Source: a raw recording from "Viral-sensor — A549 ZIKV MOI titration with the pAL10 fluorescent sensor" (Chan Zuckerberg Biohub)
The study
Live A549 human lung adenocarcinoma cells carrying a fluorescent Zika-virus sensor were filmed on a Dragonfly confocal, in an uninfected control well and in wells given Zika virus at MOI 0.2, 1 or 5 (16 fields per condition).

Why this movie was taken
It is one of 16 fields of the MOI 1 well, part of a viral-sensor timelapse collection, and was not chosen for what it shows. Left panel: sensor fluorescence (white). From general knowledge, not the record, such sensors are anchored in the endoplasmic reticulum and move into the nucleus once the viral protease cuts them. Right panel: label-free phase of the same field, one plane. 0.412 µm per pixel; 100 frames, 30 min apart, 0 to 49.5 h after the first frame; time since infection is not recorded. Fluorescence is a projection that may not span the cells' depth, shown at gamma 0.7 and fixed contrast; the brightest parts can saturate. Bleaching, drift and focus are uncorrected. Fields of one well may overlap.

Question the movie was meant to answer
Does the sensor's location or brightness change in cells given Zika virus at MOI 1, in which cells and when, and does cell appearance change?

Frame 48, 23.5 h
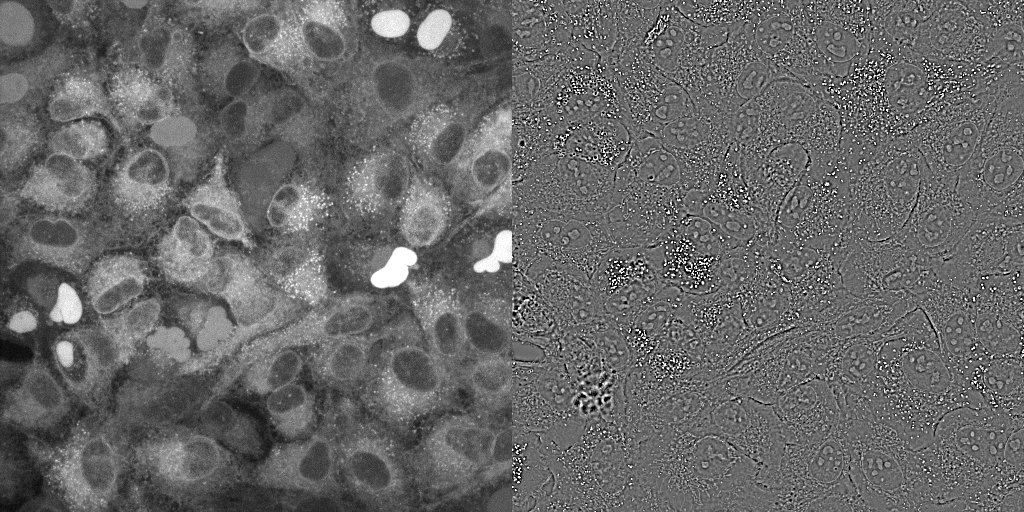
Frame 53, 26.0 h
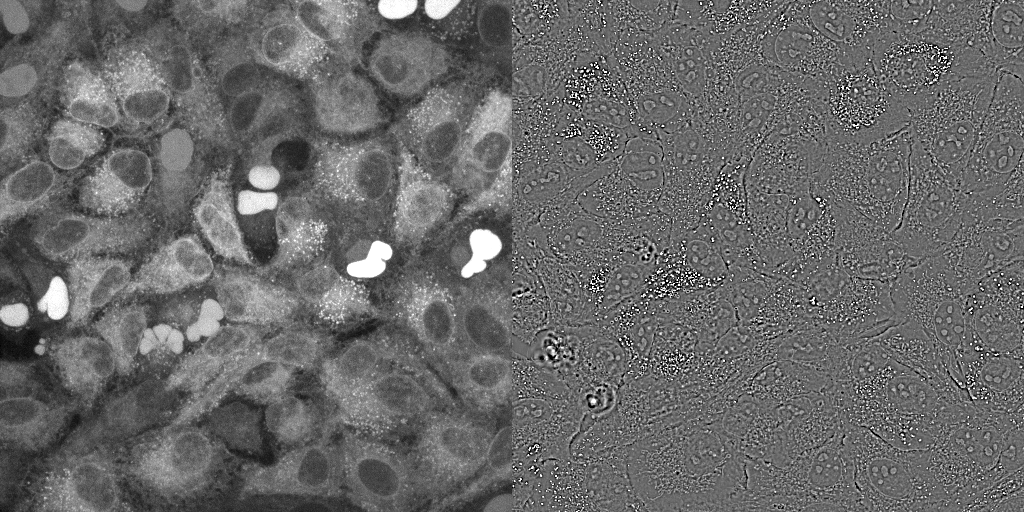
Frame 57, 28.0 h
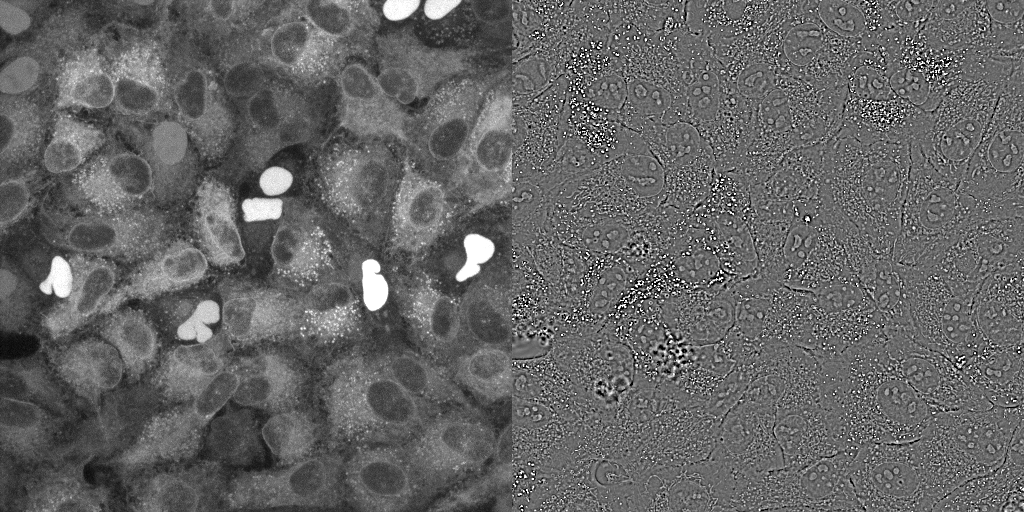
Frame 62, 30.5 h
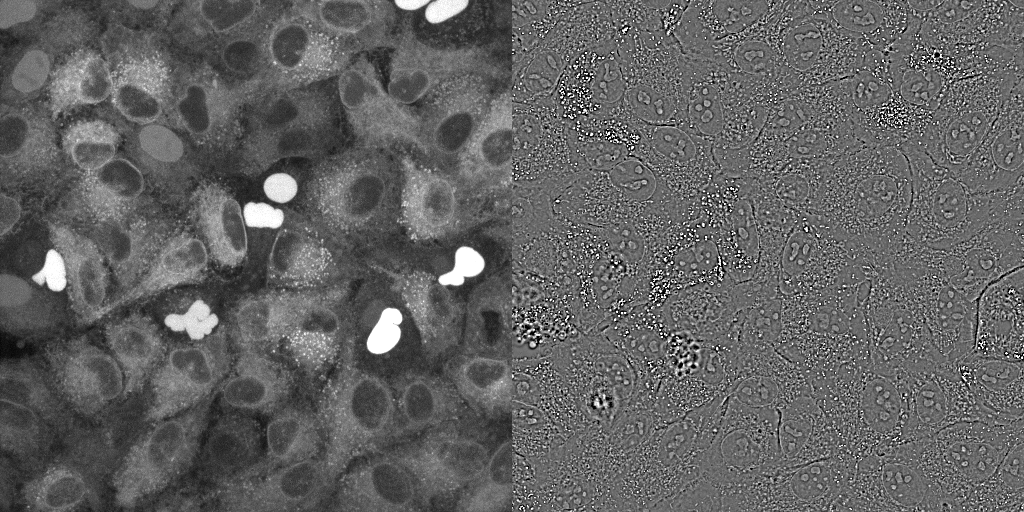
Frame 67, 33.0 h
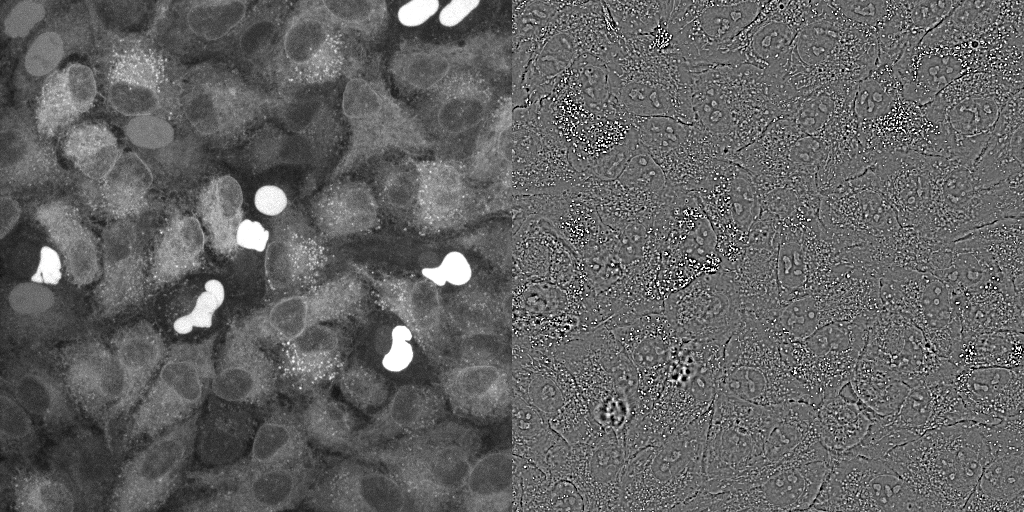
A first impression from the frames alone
No new interphase cell begins filling for the last 27 h, even next to long-filled cells. Seen: clear onsets run from about 11 to 22.5 h, then stop until 49.5 h, although uncut neighbours remain in contact with filled cells, keep ER-bound sensor and go on dividing. Known: infected cells normally release progeny virus within such a span, and A549 cells can mount interferon responses. Inference: spread may be blocked by paracrine antiviral signalling, the filled cells may release little infectious virus, or the sensor may miss weak secondary infection. A minority of positive cells also seems low for a nominal MOI of 1, but effective MOI here is unknown.

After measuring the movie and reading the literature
Zika sensor lull is local, not general
In this one field we found no cell that starts to light its nucleus after about 23 hours, but five cells in another field of the same well and two in a lower-dose well light up later, three of them beside cells already lit, so the lull does not show that the virus has stopped spreading.

Tests that would show a block on spread were not possible here: no viral antigen, interferon signal, virus titre or MOI 5 movie was available, and the one test that could be run, looking for later onsets in other fields, came out against it.

The sensor sits in the ER of A549 cells and, once cut, fills the nucleus. The first reader saw no new filling in the last 27 h of one MOI 1 field. That is nearly right. A corner cell missed by the reader, and at first by me, becomes clearly filled at frames 46-48, about 23 h. After that, of 7 strict tracks first detected after frame 46, none is a further interphase onset: three are already filled nuclei, one is a daughter of a dim filled cell, two are dim nuclei present since the early hours, and one is the corner cell. The count of filled nuclei plateaus at 7-10 from frame 37. Only one uncut neighbour was measured over time; the others were looked at in four frames.

The wider claim fails its own test. In field 2000 of the same well, five cells fill between about 28 and 37.5 h; four were traced from a ratio near 1 to 4-10 and the fifth fills while touching filled nuclei. In the MOI 0.2 field two cells fill at about 44-45 h and 47 h, the latter between two cells filled for over 15 h. Field 3001 is undecided: all six of its filled tracks start at an edge. The sampled uninfected field has none. Late filling is detected under similar dimming, so bleaching is a poor explanation, although weak cleavage could be missed in a projection that may not span the cells.

Chance in a small patchy field is the likeliest account (about 75%). The hand-counted difference between the two MOI 1 fields is not significant (p=0.12) and shrinks if the corner cell counts as late. Local interferon or crowding remains possible and untested. Whether late onsets are second-round infection is inference.

There is no source paper. Late spread of a flavivirus in interferon-competent A549 cells is published for dengue (PMC4697809), restriction of Zika by added interferon in A549 is published (PMC7290589), and a Zika cleavage reporter in A549 exists (PMC5850402). What remains is an ordinary lull in one field.

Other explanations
(1) Local interferon state: about 15%. For: added interferon strongly restricts Zika in A549 (PMC7290589). Against: late onsets beside filled cells in two fields. No interferon readout, so untested. (2) Crowding: about 10%, may act with others. This field is 94-100% covered from about frame 12; field 2000 reaches 95% and still has late onsets; MOI 0.2 goes from 15% to 77%. (3) Sensor loss, bleaching or focus: under 10%; late filling is visible in field 2000 under similar dimming and uncut cells keep nuclear rims. Weak cleavage below detection is not excluded. (4) Little progeny virus from filled cells: needs titration, untested. (5) Repeated frames: none.

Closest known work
Nearest: PMC4697809 (opened, passages). Reporter dengue virus live in interferon-competent A549 cells: first positives at 22 h, most cells turning positive at 36-72 h attributed to secondary spread, with very uneven single-cell interferon responses. Same: cell line, flavivirus, late onsets. Differs: dengue, reporter virus, interferon readout, low MOI. Left as new here: only that one Zika field had a lull after about 23 h, which is not a finding about spread. Others: PMC5850402 (opened, passages), cleavable NLS-GFP Zika reporter in A549, MOI 10, follows infected and uninfected neighbours; no halt in onsets in the passages read. PMC12336820 (opened, passages), ER-anchored GFP-NLS reporter, dengue in U2OS, nuclear signal from about 12 h. PMC7290589 (opened, passages), interferon pretreatment cuts Zika >100-fold in A549. PMC9606669 (opened, passages), loss of DNA-PKcs increases Zika spread in A549. PMC7935137 (not opened, abstract opening), model of paracrine interferon as ring vaccination.

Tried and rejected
Fixed-threshold counts mix later brightening with new onset. The loose detector gave many false positives from bright perinuclear ER. The strict threshold lags onset by several frames and is crossed by old dim nuclei late in the movie, so its tracks were judged by eye. My first report said 14 late loose tracks and no onset after frame 45; a recount gives 15, and one of those not first put on a sheet was the corner cell. Cross-correlation for field overlap was unreliable, scoring 0.4-0.9 for placements that disagreed between frames. Some hand anchors were noisy (cell A at frame 46 fell on a filled neighbour). Divisions of filled cells were rejected as onsets. Could the display have made the result? The projection may miss part of the depth, and gamma and fixed contrast could hide weak filling in stacked cells or near focus loss; they could not create the late filling seen in other fields, where single nuclei rise over many frames.

